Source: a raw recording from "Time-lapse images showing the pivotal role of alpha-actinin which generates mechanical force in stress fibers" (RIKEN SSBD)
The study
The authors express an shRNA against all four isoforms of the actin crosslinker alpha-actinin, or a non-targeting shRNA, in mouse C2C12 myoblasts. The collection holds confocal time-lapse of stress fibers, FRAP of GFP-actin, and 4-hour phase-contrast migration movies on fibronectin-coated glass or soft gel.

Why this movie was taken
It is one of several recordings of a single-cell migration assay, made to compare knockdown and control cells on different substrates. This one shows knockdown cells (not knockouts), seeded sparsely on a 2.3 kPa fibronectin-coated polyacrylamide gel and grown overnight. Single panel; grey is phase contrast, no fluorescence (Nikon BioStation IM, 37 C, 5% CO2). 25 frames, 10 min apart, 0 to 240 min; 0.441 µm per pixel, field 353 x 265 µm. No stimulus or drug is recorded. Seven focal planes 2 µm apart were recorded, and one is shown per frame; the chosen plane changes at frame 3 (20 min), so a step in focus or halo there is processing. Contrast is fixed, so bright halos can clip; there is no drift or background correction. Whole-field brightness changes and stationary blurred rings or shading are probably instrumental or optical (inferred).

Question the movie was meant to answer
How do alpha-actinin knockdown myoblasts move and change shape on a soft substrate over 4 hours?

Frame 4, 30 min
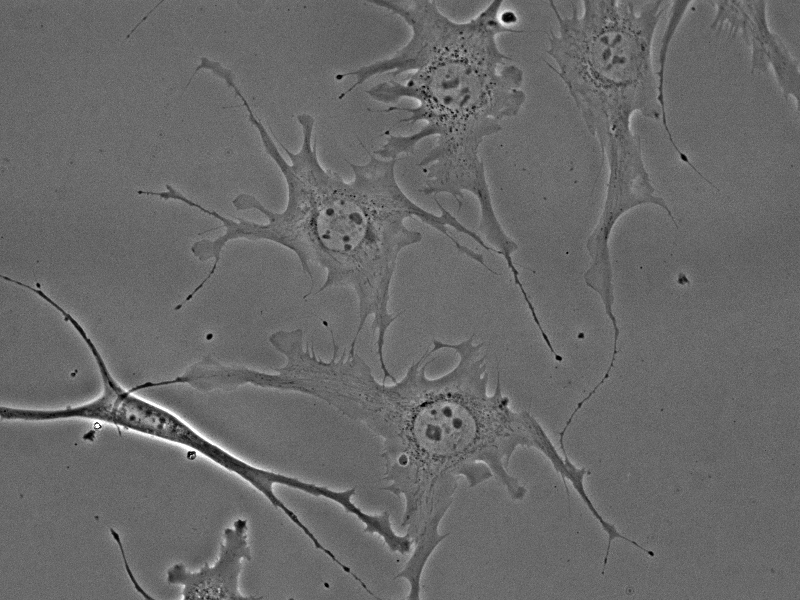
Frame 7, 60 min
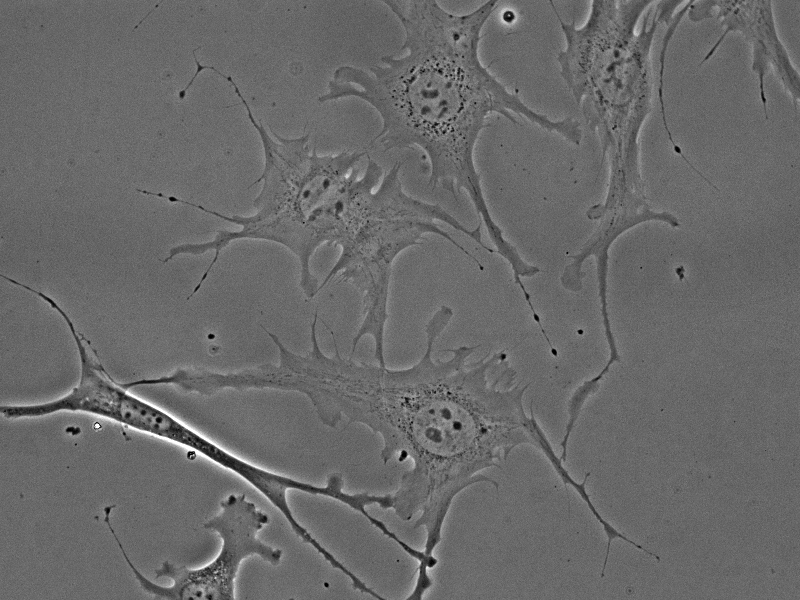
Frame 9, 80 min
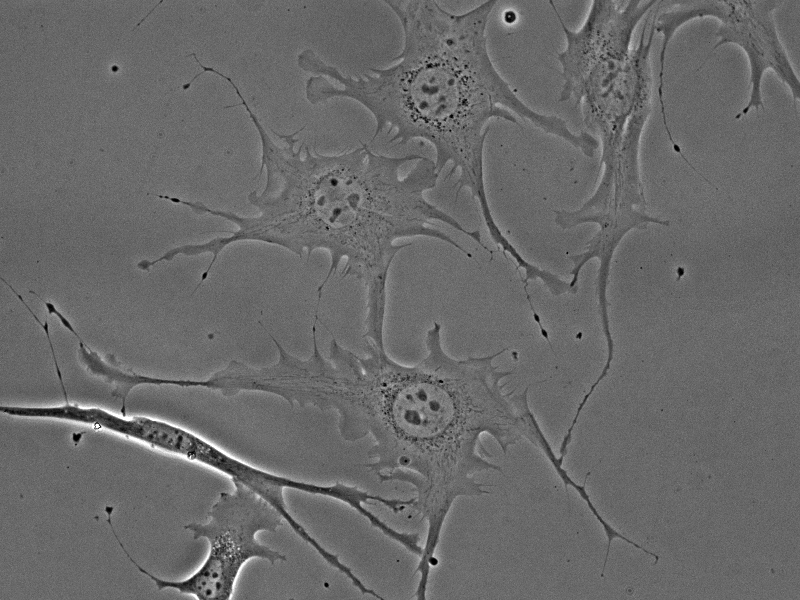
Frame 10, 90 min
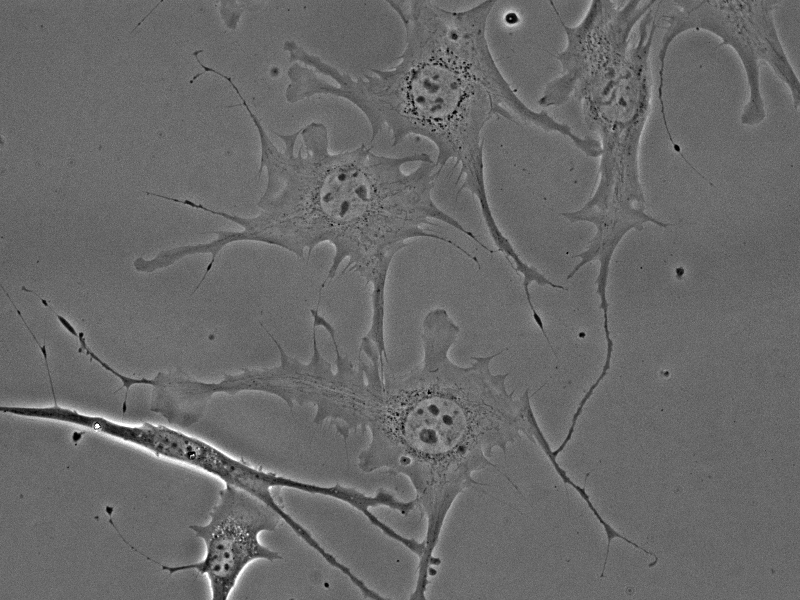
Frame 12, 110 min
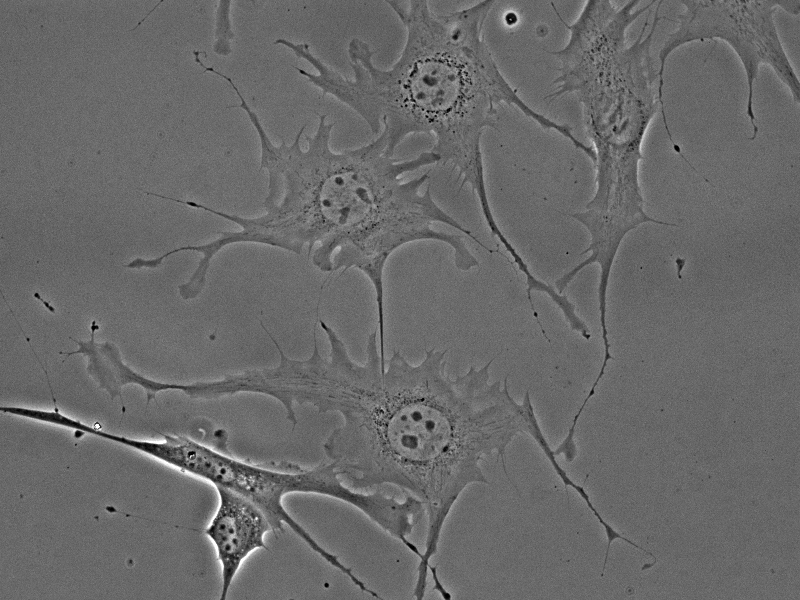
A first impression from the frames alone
Lamellar patches travel outward along thin arms in repeated pulses and collapse at the tip. Seen: a spread patch moves down the right-hand cell's thread at about 30-60 min, and more patches follow at about 130-190 min. The arm narrows behind each patch, and the patch shrivels to a dark knot at the tip. Known: actin waves in neurites carry growth-cone-like swellings outward. Inference: these crosslinker-depleted myoblasts may feed their arms in packets from the body, instead of sustaining a stable front at the tip. A pulse that ends in collapse could explain vigorous protrusion with little travel.

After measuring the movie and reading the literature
Spread patches travel outward along one myoblast arm
On one long arm of one cell with lowered alpha-actinin, about six thin spread-out patches appeared in three hours and four could be followed to the tip at roughly 2 micrometres per minute, resembling the known waves of young nerve cells, but whether the missing protein causes it was not tested.

What the claim most needs could not be run: faster imaging, an actin or volume marker, and same-day controls. Cause and mechanism are therefore untested.

What is seen is this. On one arm of one knockdown cell, about 100 um long, thin spread patches appear about six times in three hours. Four of the six can be followed to the tip; two, at 70 and 190 min, are lost midway. The clearest flares near the base at 30-40 min, is in the middle at 50, near the tip at 60 and gone at 70, leaving a narrow shaft.

Measured along the straightened arm, each frame best matches the next when shifted outward, about 1.9 um/min; the outward bias exceeds shuffled order (right side p = 0.002; second tracing p = 0.036 and 0.014). These values are uncorrected, and the arm was picked because it seemed to pulse. An earlier measure showed no bias (p = 0.334); it had counted a neighbour's tip and a side branch as arm. A patch moves about its own length between frames, so unbroken travel is inferred.

The other named arms differ. The middle cell's arm shows patches while its tip advances about 28 um, which speaks against futile pulsing. The lower cell's patch partly moves inward. The tip knot often precedes a patch, so arrivals briefly re-spread it.

Display choices are an unlikely source. One of seven focal planes is shown, without projection or averaging; it changes only at 20 min, before the scored patches. A patch leaving that plane could still explain some losses, and 10-minute sampling could make separate local spreadings look like travel.

The nearest paper opened, PMC4805541, describes neuronal actin waves at 2-3 um/min, one or two an hour, widening the shaft; PMC5741660 adds brief tip enlargement without net growth. What is left as new is the myoblast setting, on one strong arm.

Elsewhere, 1 of 3 other knockdown movies gives a weak hint by eye (0207_6). In 0 of 2 controls is there a comparable pulse, but just one process in each was measured, thick or tense. Both controls are labelled 0204; the pulsing cells are labelled 0207; and the 0204 knockdown tail looks smooth like controls. So no difference due to alpha-actinin can be claimed.

The source paper was not available. Passages of a review citing the probable source mention no travelling patches, and nine searches found no report of them in myoblasts. A plausible new case of a known behaviour.

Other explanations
1. Independent local re-spreading at successive sites (about 20%). For: 10 min gaps, step about equal to patch length, 2 of 6 patches vanish midway. Against: outward-ordered profiles (p = 0.002) and abutting extents in f5, f6, f7.
2. Passive movement of cytoplasm or volume along a tense thread (about 10%). For: a control thread (0204_4) carries a slowly drifting dark spindle. Against: here patches are pale, wide and flat.
3. Focus, halo or neighbour artefact (about 5%). The shown plane changes only at f3, before the scored patches; the neighbour's tip touches the left side at about f12-20, and right-side-only analysis keeps the shift.
4. On cause: a property of well-spread multipolar C2C12 cells, or of that day's gels, instead of the knockdown. Fully open; the 0204 knockdown tail looks smooth like the 0204 controls.

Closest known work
NEAREST, opened (passages): PMC4805541, neuronal actin waves, 1-2 per hour, 2-3 um/min, body to tip, widen the shaft and add volume. Same: direction, speed, rate, widening. Differs: hippocampal neurons, actin imaged. Left as new: only the setting, a myoblast arm (knockdown, soft gel), without proof of actin.
PMC5741660 (opened, passages): 2-3 per hour, 2-3 um/min; tip briefly retracts and enlarges, no net growth. Neurons.
PMC5372798 (opened, passages): wave interval depends on proximal neurite width; material builds up in the body first. Resembles the 'packet' idea; neurons.
PMC3206032, PMC4289068 (not opened; abstracts): ventral adhesive waves and circular dorsal ruffles, i.e. actin waves in non-neuronal cells; the abstracts do not describe thin arms.
PMC11347286 (opened, passages): alpha-actinin knockdown C2C12 mechanics; no waves in passages read.

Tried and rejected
Threshold-width kymograph: p = 0.334, no outward bias; set aside because the width map shows the neighbour's tip and a side branch scored as arm. Condition comparison: set aside because date and cell shape differ, only two control processes were measured, and cells in both control movies round up and divide. Automated trace of the 0204_7 knockdown tail failed after about four frames on background rings, so its numbers are not used. Control tests were null: 0204_6 p = 0.816 and 0.576 (9 frames only); 0204_4 p = 0.27 and 0.14; these are thick or tense processes, not matched arms, so they do not prove absence. A first run returned nothing.

